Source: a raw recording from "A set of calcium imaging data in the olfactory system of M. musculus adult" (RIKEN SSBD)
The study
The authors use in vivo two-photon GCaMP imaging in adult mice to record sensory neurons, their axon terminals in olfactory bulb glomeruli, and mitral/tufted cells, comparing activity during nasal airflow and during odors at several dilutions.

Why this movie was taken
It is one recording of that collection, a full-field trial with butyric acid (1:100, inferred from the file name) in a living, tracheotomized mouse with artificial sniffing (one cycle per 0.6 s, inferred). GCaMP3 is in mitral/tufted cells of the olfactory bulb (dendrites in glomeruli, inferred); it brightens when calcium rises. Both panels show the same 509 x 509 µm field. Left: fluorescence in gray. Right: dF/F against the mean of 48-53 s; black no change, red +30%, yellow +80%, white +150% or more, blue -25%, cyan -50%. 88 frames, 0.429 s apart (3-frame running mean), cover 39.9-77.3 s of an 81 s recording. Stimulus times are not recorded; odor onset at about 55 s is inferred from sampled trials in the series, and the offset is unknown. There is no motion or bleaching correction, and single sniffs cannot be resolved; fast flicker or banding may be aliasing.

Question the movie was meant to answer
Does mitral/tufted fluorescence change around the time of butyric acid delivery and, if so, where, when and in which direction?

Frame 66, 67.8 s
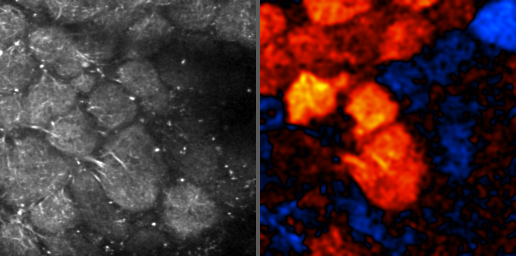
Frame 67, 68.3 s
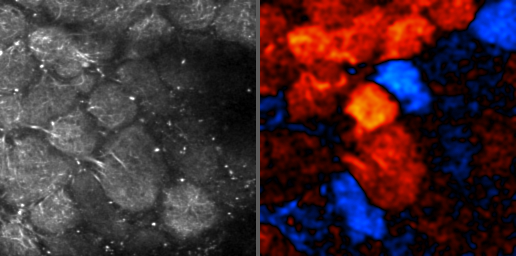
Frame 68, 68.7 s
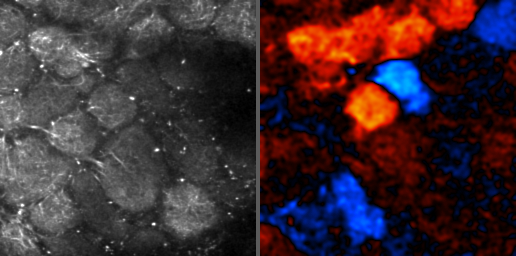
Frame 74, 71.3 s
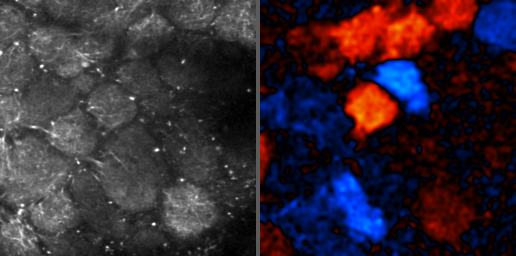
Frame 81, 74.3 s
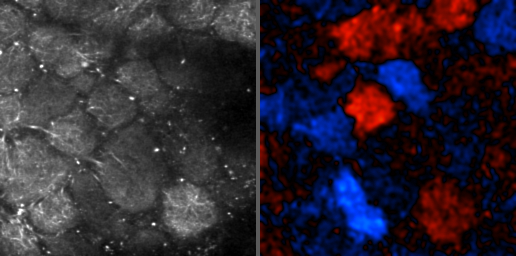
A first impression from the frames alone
Touching glomeruli excited together by the odor split into opposite states after offset. Seen: both rise at 55.4 s. At 67.8-68.7 s the bright one falls below reference to about -40% while the dim round one rebounds from about +38% to +50%. Both then relax toward baseline over several seconds, across a sharp border. The earlier notes report the same pattern in both repeat trials. Inference: asymmetric inhibition between channels, or different dependence on airflow. Opposite signs across one border are hard to explain by bleaching, global movement or light spread. The roughly mirrored decay hints at a shared cause, but two independent slow processes would look similar.

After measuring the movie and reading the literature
Touching glomeruli take opposite states after odor ends
In three of three recordings of one mouse bulb field, two touching odor-processing units both brighten during butyric acid, then one stays bright while the other goes dark for several seconds; nothing measured shows that one causes the other, and mixed after-responses of this kind are already known.

Two touching glomeruli, the round territories where mitral and tufted cell dendrites receive one receptor's input, were both excited by butyric acid and then parted when the odor ended. This was seen in three of three trials of one field, one pair and one odor. The bright one fell from about +13% to about -34%, while the dim one stayed high and rose slightly, by about 10 percentage points, before both relaxed over 5-7 s. The fall is the large effect; the rise is small and below the initial odor response.

Processing could not readily create it. The running mean (three frames) blurs timing by about 1 s and damps the sniff ripple, the detector offset makes percentages approximate, and the excerpt ends before full recovery, so decay times are uncertain. None of these gives opposite signs across one border. Drift was at most 0.3 pixel, and the gray panel agrees.

The proposed link between the two is untested by intervention, and the tests available do not favour it. Opposite-sign neighbours are no commoner than chance (3 against 3.4 expected, p=0.69), and none of 12 alternative settings showed enrichment, though counts are small. The mirrored decay is not specific: rebounders elsewhere in the field mirror the bright glomerulus as well as its partner does. Another glomerulus is suppressed without a rebounding neighbour. Across three trials, more activity in the dim one did not go with deeper suppression. Against my reading, this pair has the strongest contrast of any touching pair, and suppression is slightly deeper near the border in two of three trials. One-way inhibition therefore remains possible, at about 8%.

My reading is that each glomerulus follows its own course. The dim one's ripple at the aliased sniff rate stays 2.6-2.8 times larger than before odor, with a phase displaced by 45-59 degrees against two references, while those references move by 10 degrees or less after offset and 25 or less during odor. I infer that it is still driven on each sniff, perhaps by lingering odor, and that the bright one has temporarily lost part of its airflow-driven activity. Whether this starts in sensory neurons or in bulb circuits is unknown.

The nearest paper opened, PMC13066794, already describes post-odor suppression and rebound across mouse mitral/tufted glomeruli. Its inverted pattern is not reproduced here (r=-0.09). What remains is one local example. The probable source, Iwata and colleagues 2017, could not be read, so whether Figure S4 plots this is unverified. Recording sensory terminals in both glomeruli with an odor monitor would decide between the routes.

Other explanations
Probabilities 1-4 sum with the 70% above to 100%; the two routes under A and B are sub-cases of that 70% and cannot be separated here.

A. Lingering odor at falling concentration keeps dim active (about 35 of the 70%). For: ripple phase still displaced toward its odor value; non-monotonic glomeruli are known (PMC11908152). Against: no concentration trace; most of the phase shift is already undone; several odor-driven glomeruli collapse within about 1 s.

B. Sensory adaptation or after-suppression lowers airflow-driven tone in bright; independent circuit recovery in dim (about 35 of the 70%). For: bright has sniff-locked activity before odor, with a ripple of 0.013-0.023 just after offset against 0.034-0.036 before. Against: no sensory-terminal recording.

1. One-way inhibition of bright by dim (about 8%). For: shared timing; this pair has the largest post-offset contrast of any touching pair in all three outlines tested (-0.27 against +0.42); in main, bright is slightly more suppressed near the border (-0.33 to -0.36 near, -0.30 far; trial 2 -0.30 to -0.31 near, -0.28 far; trial 3 nearly flat). Against: the four tests above. Dim was even higher early in the odor while bright was excited, though odor drive could mask inhibition.

2. Field-wide or feedback inhibition acting on glomeruli unequally, without a pair link (about 18%). For: same-time changes at many sites. Not testable here.

3. Other biological cause (about 2%).

4. Motion, bleaching, light spread, saturation or display artefact (about 2%). Against: a check, 12 checks, opposite signs, three repeats.

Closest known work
Nearest, opened: PMC13066794, two-photon imaging of mitral/tufted glomerular dendrites in awake mice; distinct, anticorrelated ON and OFF populations after 5 s odors, with suppression after offset and rebound excitation discussed. Same: glomerulus-specific post-odor states of both signs lasting seconds. Different: awake, GCaMP6f, population vectors; no touching-pair analysis in the passages read. Here field-wide ON/OFF correlation is near zero (r=-0.09), and dim is positive in both periods, so this field does not reproduce the inverted pattern. What is left as new is only this local example with butyric acid and artificial sniffing.

PMC11908152 (passages opened): non-monotonic mitral/tufted glomeruli explained by intra- and interglomerular inhibition.
PMC8059884 (passages opened): suppressed calcium responses nearly always come with suppressed glutamate input; little evidence for lateral suppression. Concerns odor responses, not neighbours after offset.
PMC13116878 (passages opened): glomerulus-specific, partly airflow-driven basal activity; reports it suppressed under anesthesia, which limits its use here if this mouse was anesthetized.
PMC3610170 (passages opened): offset responses in awake mice can follow sniff bursts; here sniffing is artificial (inferred).
PMC6367436 (not opened, abstract): strong lateral inhibition is scarce and comes from a handful of unorganised surrounding glomeruli.
PMC3578271 (not opened, abstract): juxtaglomerular neurons code odor offset.

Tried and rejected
- Mirrored decay as a sign of coupling: rejected as non-specific; non-partner rebounders mirror bright as well. Decay constants elsewhere run from 3.5 s to no measurable recovery.
- Frame-to-frame anticorrelation as mutual inhibition: residuals correlate at +0.41/+0.40/+0.72 before odor and -0.44/-0.57/-0.51 during it. Rejected: this is mostly the aliased sniff ripple with a changed phase.
- A persistent phase shift in the neighbour near row 132, column 72: withdrawn. It is only -9 to -27 deg after offset, within reference wobble.
- Absolute sniff phase: not usable, because it changes with the assumed alias frequency; only relative phases are kept. The corner reference is itself mildly suppressed by odor.
- Opposite neighbours as a field-wide rule: not enriched.
- Same-sign neighbours enriched (7 against 3.0, p=0.022), inflated by single glomeruli cut into two regions.
- Motion, repeated frames, saturation: rejected.

